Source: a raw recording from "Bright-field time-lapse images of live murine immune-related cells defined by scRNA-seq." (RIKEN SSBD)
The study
The depositors filmed single live mouse cells in bright field, isolated them with an automated cell picker and profiled them by single-cell RNA sequencing, which gave each cell its type. One set covers three cell lines (T cell, leukemia, hematopoietic progenitor); the other covers primary peripheral blood mononuclear cells (CD4+ T, CD8+ T and B cells).

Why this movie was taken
It is one of many single-cell recordings in a collection that pairs label-free images with a sequencing-based identity. This cell was typed as a primary blood B cell. Greyscale transmitted light, Nikon Ti2-E inverted microscope, 20x objective, one focal plane; there is no reporter, and brightness is optical contrast that depends on focus. 30 frames, 1 min apart, 0 to 29 min. The field is a 32 x 32 µm crop, enlarged 4x (0.08 µm per pixel as shown) with fixed contrast; no frames were dropped or averaged. The crop appears to be re-centred on the cell in each frame (inferred), so travel cannot be measured. No treatment, stimulus or control is recorded; medium, temperature and substrate are unknown. The recording was not chosen for any event.

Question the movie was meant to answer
What do the shape, size, outline and internal texture of this B cell look like over 29 min, and do any of them change?

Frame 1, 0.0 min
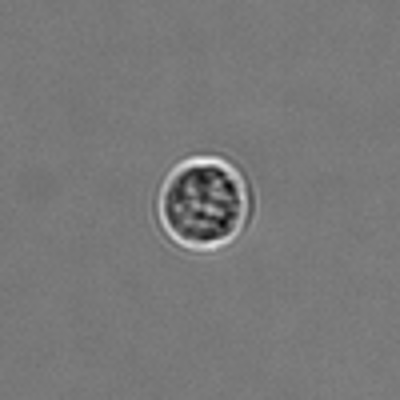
This primary mouse blood B cell is round, about 6 to 7 µm across (the bright refractive rim makes the exact edge uncertain) and only slightly longer in one axis. That size fits a small resting lymphocyte rather than an enlarged, activated blast, though size alone cannot settle activation. The smooth outline, with no leading edge, uropod or bleb, suggests that cortical actin and membrane tension are holding the cell close to a sphere, with little spreading on the substrate.

In resting B cells generally, a nucleus rich in condensed chromatin fills most of the volume, leaving a thin shell of cytoplasm with a few mitochondria and vesicles. The coarse light and dark mottling here probably comes mostly from that chromatin plus overlying organelles, but without a label no patch can be assigned, and the pattern also depends on focus. The continuous rim and textured interior give no sign of rupture or collapse.

In the body, such cells circulate and become polarised and motile when chemokines, adhesion ligands or antigen engage their receptors. No stimulus is recorded here, so the movie probes baseline behaviour: whether the cortex keeps the cell round, and whether its contents rearrange over 29 min. One frame cannot show either.

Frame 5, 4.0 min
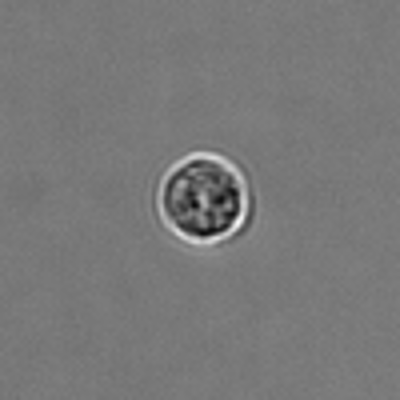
The B cell keeps its size and near-round form, but its contents do not hold one arrangement. The mottling is different at each minute, and no patch can be followed securely from one frame to the next. Chromatin in a resting lymphocyte would not normally be remodelled that fast, so the likelier causes are the loosely attached cell turning or tilting, its nucleus turning, or organelles shuffling in the thin cytoplasm. A small focus drift would also change the pattern, and one plane cannot separate these.

The cortex is less uniform than the first frame suggested: one side flattens and carries a shallow notch at 2 min, still faintly present at 3 min and largely gone by 4 min. This could be a brief local change in actomyosin tension or a standing dimple turning through view. At 4 min a thin dark crescent lies just outside the rim on that side, with a faint bright haze beside it. Together they could be a thin, out-of-focus membrane margin or a fringe from an edge that has tilted. The cell forms no front-rear axis, so nothing here indicates polarisation or activation.

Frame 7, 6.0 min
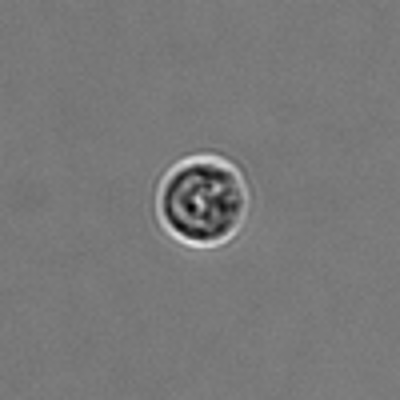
The B cell stays round and about the same size, and for one minute its contents can be followed. From 4 to 5 min the pale centre and the dark band beneath the cortex keep their arrangement but turn together by about 20 degrees. The dark crescent outside the rim moves round in the same sense, so the whole cell probably turned in the image plane rather than its nucleus alone.

At 5 min a blurred bright streak extends up to about 1 µm beyond one pole, stronger than the haze at 4 min, and has nearly gone by 6 min. A short-lived membrane process or margin, mostly out of focus, would fit, as would debris or the fringe of a lifted edge. It is too brief to show polarisation.

By 6 min the mottling has become a nearly continuous dark arc beneath the cortex, open on one flank, around a paler band and a mottled centre. One possibility is a nucleus seen off-centre within its thin cytoplasm. However, the refractive rim also thickens, so a small shift in the cell's height relative to the focal plane could sharpen this ring without anything moving inside.

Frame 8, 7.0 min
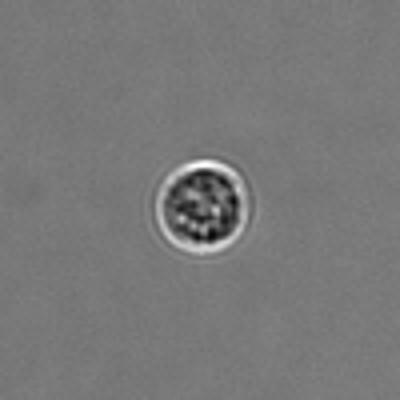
The B cell's ordered ring lasts no more than a minute or so: its contents return to coarse mottling while the cortex keeps the same size and a nearly circular outline. The dark band beneath the cortex, open on one flank at 6 min, is now strong on that flank and weak on the opposite one. The pale centre with dark material on either side can no longer be recognised. This weakens the earlier suggestion that the cell was barely rolling. A loosely held cell could roll or turn its nucleus this far in a minute, but the rim and its surrounding fringe also brighten, so a change in height relative to focus probably contributes.

Several small bright spots now lie in a loose arc on one side of the interior. They could be vesicles or lipid droplets acting as tiny lenses, or gaps between chromatin clumps. The cortex forms no bleb or protrusion, so the cell remains unpolarised.

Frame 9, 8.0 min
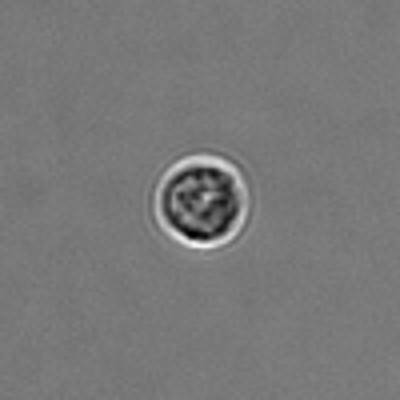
The B cell again shows a dark band beneath its cortex, now nearly closed and heaviest at one pole, around a paler, mottled interior. A similar ring appeared at 6 min and broke up by 7 min, so the cell seems to pass between recurring views rather than progress toward a new internal state. That favours a change in tilt or height relative to focus over true reorganisation, although a nucleus shifting within its thin cytoplasm remains possible.

The arc of small bright spots is gone, leaving one bright patch near the centre. Lipid droplets or vesicles would not be expected to vanish together within a minute, so they more likely left the focal plane, or the spots were only gaps between denser material.

The cortex dips slightly on one flank, where the rim bends inward, and flattens a little near the heavy pole. The cell keeps its size, forms no protrusion or bleb, and remains unpolarised.

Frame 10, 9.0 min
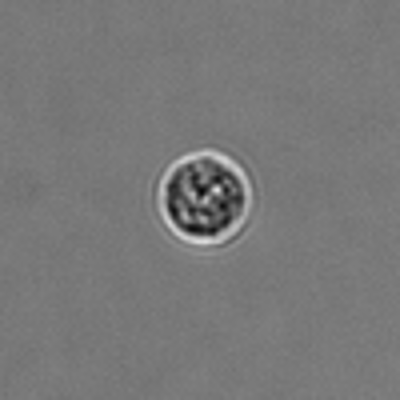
The B cell's cortex changes shape slightly while its size holds. The dip seen at 8 min has smoothed out, a blunt corner now marks one pole, and the flank near the heavy dark pole is flatter. If the cell had simply turned within the image plane, the dip and the dark pole should have moved together, yet the dark pole stays almost in place. Small local changes in cortical tension are therefore plausible, although tilting could bring different contours into view. The corner is too shallow to call a protrusion, and the cell remains unpolarised.

Inside, the dark band breaks into coarse clumps, except at that pole. The central bright patch may persist as a sharper spot roughly half a micrometre farther out, which would fit a vesicle or droplet shifting, or a slight tilt of the cell. The rim is also thinner and dimmer, so a height change relative to focus probably explains part of the new texture.

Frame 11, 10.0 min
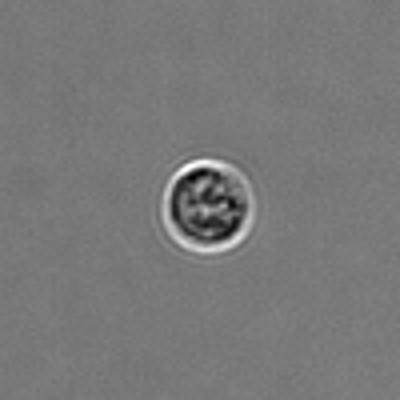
The B cell's cortex rounds up again within a minute: the blunt corner and the flat flank of 9 min are both gone, and the cell's size is unchanged. A brief local dip in cortical tension followed by recovery would fit, but so would the cell tilting those contours out of view. The dark pole used at 9 min as a fixed landmark has not lasted, because the band beneath the cortex is now heaviest at roughly the opposite pole, so the argument against simple turning is weaker.

The band is again a nearly continuous arc, as at 6 and 8 min, open on one flank where the interior is smooth and pale and the rim is faint. That flank could be organelle-poor cytoplasm beside an off-centre nucleus, or a part of the cell tilted away from focus. The sharp bright spot is no longer distinct, leaving only softer pale patches, so its suggested outward shift cannot be followed. The cell remains unpolarised.

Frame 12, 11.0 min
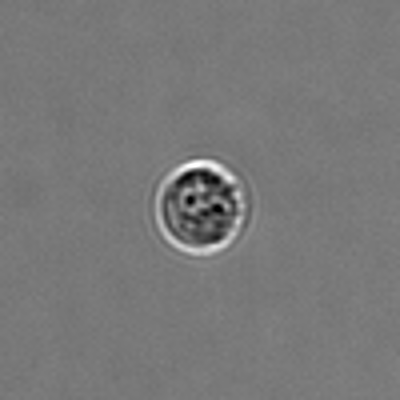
The B cell's cortex now becomes uneven on one flank, the clearest outline change so far. Where the rim was faint but smooth at 10 min, it now flattens, carries a small notch and breaks into a row of bright beads, while the rest of the outline stays smooth. A focus shift alone should alter the rim all round, so either the membrane there has changed or a rough patch has tilted into view. Local actomyosin contraction that folds slack membrane is plausible. B cells generally carry microvilli and folds, but at this resolution the beads cannot be identified. No bleb or protrusion extends beyond the outline, and overall size holds.

The pale flank seen at 10 min now contains dark material close to the edge, so it was not a lasting organelle-poor zone. Two compact dark spots stand out inside. One may be the spot near that flank at 10 min, now about half a micrometre deeper; the other has no clear predecessor. They could be organelles or chromatin clumps.

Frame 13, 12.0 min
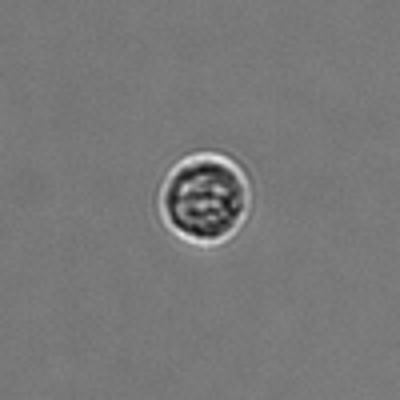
The B cell's cortex is smooth again within a minute: the notch and row of beads at 11 min are gone, and the outline is nearly circular at about the same size. A local contraction that relaxed, letting folded membrane flatten, would fit, but so would the rough patch tilting out of view. A small pale pocket bordered by dark material lies just inside that flank, where the rim is still faint, and could be a remnant of the irregular region.

Neither compact dark spot can be recognised, so the suggested inward movement of one cannot be tested. Dark bars now cross a paler interior inside a dark band open on the same flank. This ring has appeared at 6, 8, 10 and 12 min, with more broken texture between. Such alternation favours small changes in focus or tilt over repeated nuclear rearrangement, though one-minute sampling cannot establish a true rhythm. The cell remains unpolarised.

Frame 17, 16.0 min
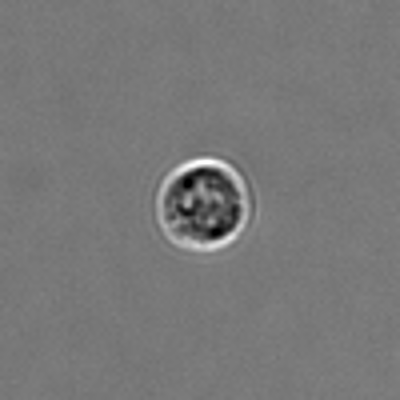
The B cell holds a local flattening of its cortex for longer than before, while keeping its size and unpolarised form. The flank flattens at 13 min, close to the patch that was irregular at 11 min, stays flat at 14 and 15 min, and is shallower by 16 min. Lasting about three frames, this fits a slow local change in cortical tension, or a flatter facet that stayed in view before tilting away. At 13 min a dark crescent and a faint haze also lie just outside the rim beside it, much as at 4 and 5 min, so the same thin margin or tilted edge may have come back into view.

A dark crescent beneath the cortex stays at one pole from 13 to 15 min while the centre keeps changing, which argues against large rolling then. By 16 min it has given way to a compact dark spot within the same arc, with a second spot across the cell. Yet the overall pattern still matches that of 15 min with a turn of less than about 5 degrees, so the cell hardly turned in the image plane. A slight tilt, a focus change or local organelle movement better explains the new spots.

The ring is absent at 13 and 14 min, so the earlier two-minute alternation was not a rhythm.

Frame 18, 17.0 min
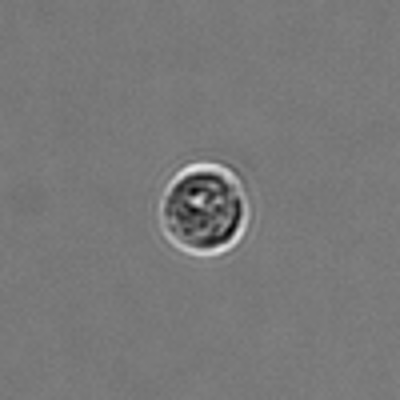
The B cell keeps its size and nearly round form while its contents take on another arrangement. The compact dark spot at one pole at 16 min has been replaced by a long dark crescent hugging the cortex. The opposite spot seems to lie about half a micrometre deeper, now beside a sharper bright patch. At both times a dark spot, a pale patch and a dark curved bar lie in that order, so this may be one group carried inward, although its spacing has changed.

A gap in the dark band has apparently shifted around the edge in the opposite sense to that spot, which argues against the cell simply turning in the image plane. Tilting, local organelle movement or a nucleus shifting within thin cytoplasm fits better, and a change in focus could turn a spot into a crescent.

The cortex flattens slightly beside the gap, where the rim is dim. This shallow facet could reflect local tension or tilt. The cell remains unpolarised, without a protrusion or bleb.

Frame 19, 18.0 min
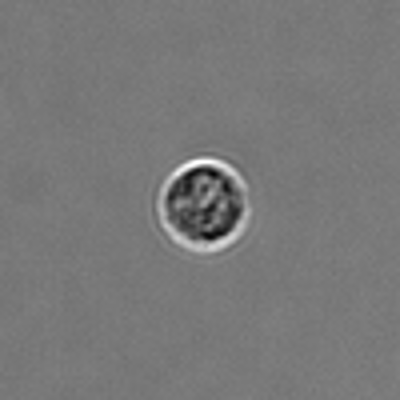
The B cell's cortex rounds up over most of its circumference, but the shallow facet at 17 min has given way to a small, sharper notch a little farther round the same flank. The rim dips inward and dims there while staying smooth elsewhere, so focus alone is an unlikely cause. A short-lived actomyosin contraction or membrane fold would fit, as at 11 min, but so would a standing dimple carried round as the cell tilts. The slightly wider outline comes with a brighter rim, so it is not evidence of swelling.

Inside, the long crescent has broken into clumps, and an oblique pale streak replaces the sharp bright patch. A dark spot, pale patch and dark bar still lie in that order, perhaps the group seen at 17 min, now 0.5 to 1 µm nearer the notched flank. Tilt or nuclear movement could carry them together, though their shapes have changed too much to be sure. The cell remains unpolarised.

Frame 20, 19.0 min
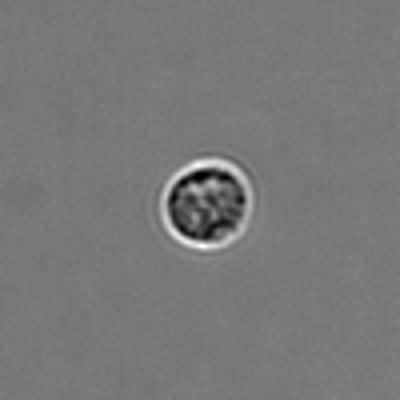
The B cell's cortex has smoothed where it was notched at 18 min, so this indentation too lasted about one frame or turned out of view. About a sixth of the way round the edge, a pale pocket 1 to 2 µm wide now lies just beneath the cortex, where the rim is dim and slightly flattened. Dark material bends inward around it. The pocket could be a wedge of cytoplasm beside an indented nucleus, a vacuole, or a surface dimple seen partly face-on. A similar pocket followed the irregular cortex at 12 min. If notch and pocket were one dimple carried round by a turn in the image plane, the contents should have turned with it, but they show no match after a turn of that size. The two are therefore more likely separate features, unless the cell also tilted strongly.

Elsewhere the dark band is strong again and nearly continuous, heaviest opposite the pocket. The spot, patch and bar followed at 18 min can no longer be identified, which weakens the idea of one group carried across the cell. Size holds, without a protrusion or bleb, and the cell remains unpolarised.

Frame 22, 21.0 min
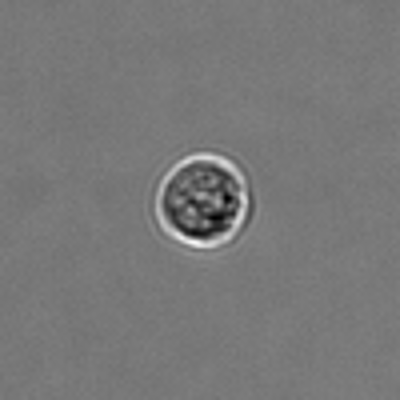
The B cell's cortex buckles again at 21 min, with a small kink and a bright bead on one flank where the rim dims. At 20 min only a faint bend was visible a little farther round that flank. The rest of the outline stays smooth, so a local membrane fold or brief contraction fits, as would a surface irregularity tilting into view. A thin dark crescent lies just outside the kink, like those at 4 and 13 min, and again could be a thin membrane margin out of focus or the fringe of a tilted edge. The cell keeps its size and remains unpolarised.

The pale pocket beneath the cortex does not stay put. At 20 min a broader, softer pale zone lies about a quarter-turn away, but the heavy dark arc has shifted much less, so in-plane turning alone cannot link them. By 21 min neither is distinct, which weakens the idea of a vacuole or a lasting nuclear indentation.

The dark band fades over half the circumference, exposing finer mottling. A dark spot may have moved about 1 µm outward toward the kinked flank between 20 and 21 min, consistent with organelle movement or tilt, though a focus change could also alter this texture.

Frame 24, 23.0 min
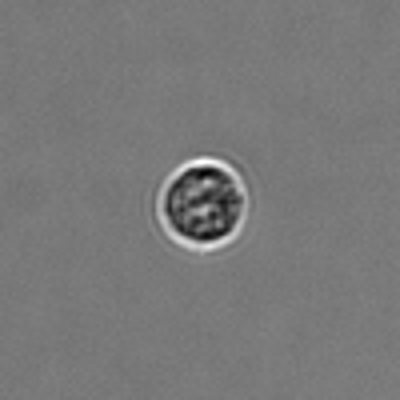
The B cell again shows something faint beyond its outline. At 22 min a blurred bright tuft, about 1 µm long, lies against the pole where the dark band is heaviest, and by 23 min it is gone. A similar haze lay at the same pole at 5 min and, more weakly, at 13 min. A thin membrane process or margin that comes and goes, mostly out of focus, would fit, as would debris or the fringe of an edge that lifts. It is too weak and brief to show polarisation. The tiny point of light left on the edge at 23 min comes from one camera pixel, not from the cell.

The cortex also stays slightly irregular on the flank that kinked at 21 min: a shallow corner remains nearby at 22 min, and a small break in the dim rim at 23 min. A lasting local fold or weakly tensed patch is therefore plausible, though similar features could be tilting into view.

Inside, fine grains at 22 min give way to a nearly closed dark ring crossed by an oblique bar that reaches this flank. The simultaneous thickening of the rim favours a focus or tilt change over chromatin remodelling. Size holds.

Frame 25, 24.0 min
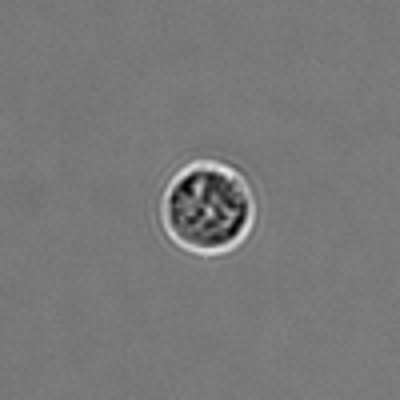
The B cell turns in the image plane by about 35 to 40 degrees between 23 and 24 min. The irregular patch of cortex moves that far round the same flank, and the dark band beneath the cortex and the pattern in the centre turn with it by a similar angle and in the same sense. A nucleus turning inside a still cell would not be expected to carry a surface patch along, so this minute is best read as the whole cell turning. The patch has thus persisted: the brighter rim ends there in a bead beside a dim stretch, with a small pale pocket just beneath. That fits a fold or rough area that belongs to the surface and survives the turn, rather than one travelling along the cortex.

The match is not complete. The nearly closed ring and oblique bar give way to dark bars, a pale wedge and a bright central spot, with heavy dark bands left on two opposite flanks, so some tilt or change in height relative to focus probably accompanied the turn. A shallow corner forms at one pole, but size holds and the cell remains unpolarised.

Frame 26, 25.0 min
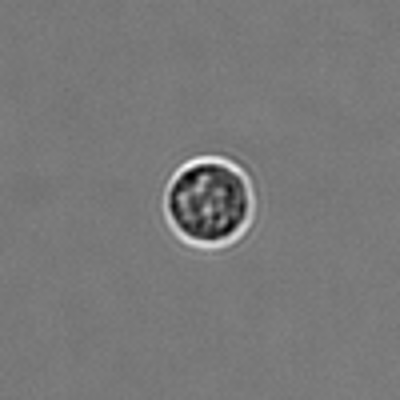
The B cell's cortex largely smooths in place. The bead and broken rim of 24 min are gone, leaving a shallow flat facet and dimmer rim on the same flank, and the corner at the pole has rounded off. A membrane fold relaxing as local tension falls would fit, though a small tilt could also hide the rough patch.

This time several internal landmarks survive the minute. The dark patch with a pale wedge beside it, the central bright spot and the heavy dark band on the opposite flank all lie within about 1 µm of their earlier places. The centre and the band beneath the cortex both match their 24 min arrangement after a turn of only 10 to 15 degrees, in the opposite sense to the turn just before. This argues against much rolling, and so slightly favours real smoothing of the cortex; the cell seems to rock rather than spin steadily one way. The bars between the landmarks have softened into blotches, and the dark ring is more continuous, probably from a small tilt or focus change, since chromatin remodelling would be slower.

Size holds, and the cell remains unpolarised.

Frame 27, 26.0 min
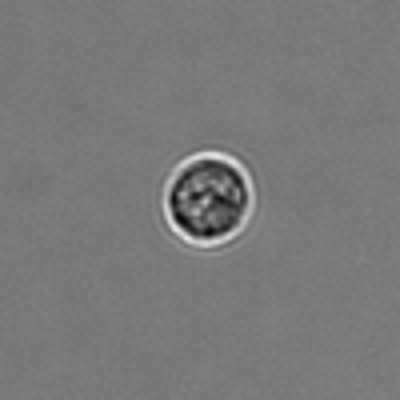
The B cell's cortex now flattens on a different side: a short facet with a blunt corner forms over the heaviest dark band, roughly opposite the flank that was irregular from 21 to 25 min. The outline also becomes slightly longer in one axis, by only a few percent. A mild, uneven change in cortical tension would fit, as would an already flat patch tilting into view. Nothing sharp projects beyond the edge, and the cell remains unpolarised.

Inside, a dark chevron now crosses the middle, with a smooth grey zone beneath one arm. The central bright spot probably persists within about half a micrometre, but the dark patch and pale wedge that lasted through 25 min are gone, and the heaviest band lies about a quarter-turn away. A simple in-plane turn should also have carried the opposite dark band round at full strength, which is not clear. Tilt, nuclear turning or a focus change is more likely; the smooth zone could be cytoplasm or nucleus.

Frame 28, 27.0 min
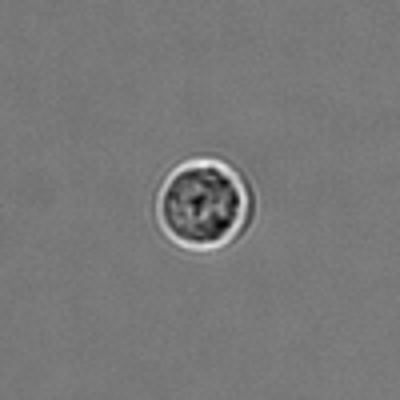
The B cell's cortex now flattens on two neighbouring facets that meet at a blunt corner, while the facet of 26 min has rounded out. One new facet lies close to the flank that was irregular from 21 to 25 min, so a weakly tensed patch may have returned there. The other lies over the heaviest dark patch, about a quarter-turn from the old facet and its dark band. A roughly 90-degree turn could carry both together, but the centre does not match: a compact, branched dark spot has replaced the chevron and bright spot. Tilting as the cell turns, or a nucleus moving separately, fits better than rigid in-plane turning alone.

Outside the corner, a dark crescent about half a micrometre wide makes the surrounding fringe lopsided. Similar crescents lay on or near this flank at 4, 5, 13 and 21 min, mostly when the cortex there was flattened or kinked. It could be a thin out-of-focus membrane margin that recurs on this side, but an optical fringe from an edge that tilts repeatedly is at least as likely. The cell's size holds, without a clear protrusion or polarity.

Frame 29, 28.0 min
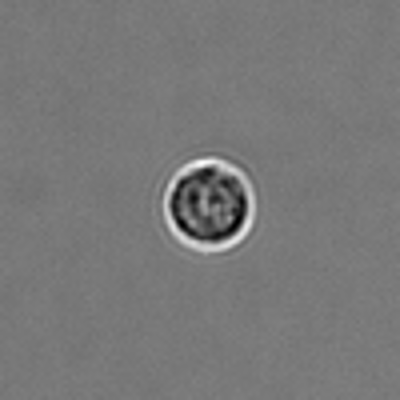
The B cell's cortex rounds up again within a minute: both facets and the blunt corner of 27 min are gone, and size holds. Relaxation of uneven cortical tension would fit, as would the cell tilting back. The dark crescent outside the corner disappears with them, leaving the surrounding fringe nearly even. This favours the tilted-edge explanation, although a thin membrane margin that withdrew cannot be excluded.

Inside, a strong dark band now follows most of the cortex, broken by a pale wedge near one end of a former facet. The wedge could be a shallow fold or cytoplasm beside an indented nucleus, and it resembles the pockets at 12 and 19 min. Two dark spots about 1.5 to 2 µm apart, with a pale streak between them, replace the single branched spot; nothing shows that it split. Tilt, nuclear turning or a focus change is likelier than chromatin remodelling. The cell remains unpolarised.

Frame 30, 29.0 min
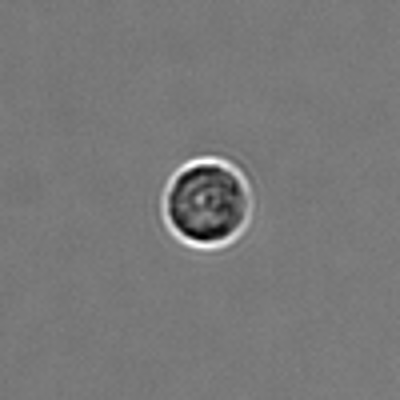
The B cell ends the recording still nearly round, unpolarised and about the same size, having probably turned once more. The dark band now opens onto a smooth grey zone beneath a dim rim, 60 to 70 degrees round from the pale wedge of 28 min. The band and the centre as a whole match their 28 min arrangement best after a turn of 65 to 70 degrees in the same sense, so wedge and opening may be the same gap carried round. The centre matches less well than the band: curved dark bars now surround a bright spot with a dark one beside it, so some tilt or focus change probably came with the turn. The bars could trace the nuclear edge or chromatin folds, but could also be optical fringes around the spot.

Over 29 min, the cortex dimples and flattens only locally and reversibly, and the texture shows no lasting trend. The cell also stays within about 1.5 µm of one place, so it does not crawl, and repeated rolling along the substrate is unlikely. This fits a quiescent lymphocyte that turns and tilts on the spot, with a mildly active cortex, though focus changes cannot be excluded.

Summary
This primary mouse blood B cell behaved like a quiescent lymphocyte: its cortex kept it nearly spherical, about 6 to 7 µm across, for 29 min, with its diameter steady to about 1%. Cortical actin and membrane tension generally hold such cells round around a large, chromatin-rich nucleus and thin cytoplasm. The outline deviated only locally and reversibly, by roughly 0.1 µm at most places: a notch at 2 min, a blunt corner at 9 min, a beaded flank at 11 min, a flattening from 13 to 15 min, a notch at 18 min, irregular cortex from 21 to 25 min, and facets at 26 and 27 min. Most of these lay on one flank. Brief actomyosin contraction or membrane folding could cause them, as could rough patches tilting into view. A faint haze appeared beyond one pole at 4 to 5, 13 and 22 min, possibly a thin membrane margin, debris or an optical fringe. The contents changed nearly every minute between coarse mottling and a dark ring beneath the cortex. In a few intervals the centre and outer band turned together, by about 20 degrees at 4 to 5 min, 35 to 40 at 23 to 24 min and 65 to 70 at 28 to 29 min, so in-plane turning of the cell explains part of the change. Tilt, organelle movement or focus shifts are likelier than chromatin remodelling for the rest. The cell never visibly polarised, spread, blebbed, crawled or divided.

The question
The movie answers this partly. It is clear for shape, size and outline: the B cell is nearly round and 6 to 7 µm across at 0, 9, 17, 24 and 29 min, with no sustained size change. Its outline is mostly smooth, with small, temporary notches, corners and facets, best seen at 9, 11, 18, 24 and 27 min. The internal texture plainly changes, from mottled at 0 min to a long crescent at 17 min, bars at 24 min and a ring around curved bars at 29 min, but without a lasting trend. Turning in the image plane is supported in a few intervals. In most others, one unlabelled plane per minute cannot show whether the contents moved, the whole cell tilted or focus drifted. Two other B cells recorded in this collection elongate and send out protrusions, so this cell's roundness is not typical of every B cell filmed.

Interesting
1. Dips and kinks in the cortex returned to one flank from 1 min to 27 min, far more often than on the opposite flank, although the contents turned and changed. A dimple fixed to a steadily turning surface should have been carried round. A weakly tensed domain held facing one way, for instance by an attachment to the substrate, could explain it, as could a cell that only rocks. Confidence is low to moderate, because the rim is optically faint on this flank and the opposite one, in other cells too. Imaging a membrane dye and LifeAct every few seconds in 3D, with and without a myosin II inhibitor such as para-nitroblebbistatin, would test it.

2. The internal pattern changed within a minute while the cell stayed within about 1.5 µm of one place. A quarter-turn by rolling without slipping would move a cell this size about 5 µm, so repeated rolling along the substrate is unlikely. At 23 to 24 min a rough patch of cortex moved with the contents, which points to the whole cell turning. Elsewhere a nucleus turning inside the cell remains possible. Surface-bound beads and a DNA dye, followed in fast z-stacks, should move together in the first case and separately in the second. Fixed cells would reveal the share due to passive motion and focus.

3. The haze beyond the edge returned to the same pole at 4 to 5, 13 and 22 min, and a dark crescent lay just outside the neighbouring flank at 4, 5, 13, 21 and 27 min. A thin, out-of-focus membrane margin could cause both, but so could an edge that tilts repeatedly. Confidence is low. A membrane dye with fast z-stacks would show whether anything there is continuous with the plasma membrane.

